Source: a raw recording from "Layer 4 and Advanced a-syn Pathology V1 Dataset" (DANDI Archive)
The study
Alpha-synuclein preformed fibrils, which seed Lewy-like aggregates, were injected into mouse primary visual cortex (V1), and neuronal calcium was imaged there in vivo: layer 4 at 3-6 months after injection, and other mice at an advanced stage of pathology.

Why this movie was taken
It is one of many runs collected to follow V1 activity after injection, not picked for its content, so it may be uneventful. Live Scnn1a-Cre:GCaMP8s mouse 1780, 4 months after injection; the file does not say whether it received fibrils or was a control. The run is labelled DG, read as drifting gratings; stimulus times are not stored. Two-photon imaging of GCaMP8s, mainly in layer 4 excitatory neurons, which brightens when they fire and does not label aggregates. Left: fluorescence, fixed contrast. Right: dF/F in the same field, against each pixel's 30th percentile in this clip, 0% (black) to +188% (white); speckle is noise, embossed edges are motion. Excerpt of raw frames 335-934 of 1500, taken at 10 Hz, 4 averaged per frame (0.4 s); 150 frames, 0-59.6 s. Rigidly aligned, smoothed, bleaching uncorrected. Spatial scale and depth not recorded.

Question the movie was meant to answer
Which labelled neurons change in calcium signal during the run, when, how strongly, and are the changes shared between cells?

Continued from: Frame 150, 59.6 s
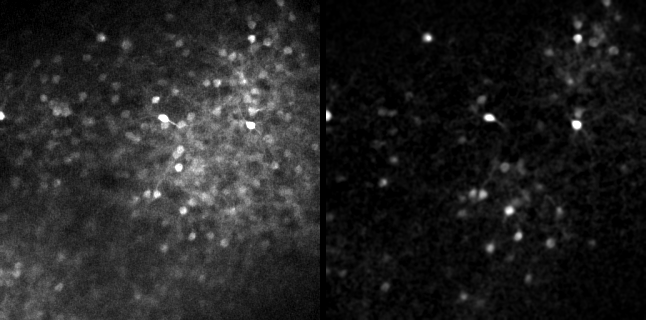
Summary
Layer 4 excitatory neurons receive thalamic input, excite one another and are restrained by local interneurons. GCaMP8s reports their spiking as calcium rises. Here, firing stayed sparse and moved among small groups of cells. Two upper cells and a flank neuron led at 2.8-13 s and fired again together at 20 s, with diffuse signal raised near 1, 4, 7, 11-12 and 14 s. After a near-silent interval at 15.2 s, new cells fired in two waves: neurons on the far side of the dense region at about 16 s, then its lower part at 17.2 s. Between about 22 and 32 s, most sharply at 26 s, the imaged plane probably moved in depth, and almost all the early active cells gave way to others. Afterwards a few neurons dominated: one in the dense region (26.8-35.6 s), then one at its edge with a process, probably a dendrite (from 38.4 s). Diffuse signal fell at 44.8 s and stayed low to 51.2 s, probably a neuropil lull. Recruitment widened from 51.6 s, and by 59.2 s lower dense-region neurons had switched on together while the edge and upper leaders continued.

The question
The movie answers this partly. It clearly shows that many neurons change, at different times, from faint transients to signals at or near the +188% display limit, which hides true peaks. Of about 220 cell-sized spots that exceeded 45% dF/F, roughly 3 to 30 were above 60% at any sampled time. The strongest include the upper cells (9.2 s), the edge neuron (40.4, 59.6 s) and a dense-region neuron (59.6 s). Sharing is partial: several cells rise within one or two frames near 11, 16, 17.2, 51.6 and 59.2 s, when resting cells change little, but many neighbours stay quiet or move oppositely. Joint onsets near 26, 31, 52.4 and 56 s coincide with changes in resting cells and are weaker evidence. Cells before and after about 26 s should not be compared as one population. Without stimulus times or treatment identity, neither grating tuning nor an effect of pathology can be judged.

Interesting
1. A few neurons stay strongly active for several seconds: one in the dense region (26.8-35.6 s) and a different one at its edge (38.4-44.0 s). This could mean sustained drive, high excitability or slow calcium clearance. I am confident of the long signals, but not their cause. Cell-targeted electrophysiology with imaging, stimulus timing and later aggregate staining could separate these.

2. Diffuse signal often fades before somata do (5.6, 13.6, 17.6, 44.8 s), while resting cells keep their contrast, which argues against a brightness or focus artefact. Perhaps shared input ends before local firing, or thin processes clear calcium faster. I am fairly sure of the order. Faster imaging with neuropil subtraction and separately labelled thalamic axons would test it.

3. The early and late active sets barely overlap. Resting cells change too: 39% of those quiet within both epochs altered their contrast more than 1.5-fold between 0-20 s and 30-45 s, against 1-12% in three other runs from this study, and neighbouring somata replaced one another. A shift in depth is therefore the likeliest main cause, though changing stimuli or brain state may add to it. A reference z-stack and an activity-independent red marker would measure the shift, and repeated identical gratings with running and pupil records would show what is left.

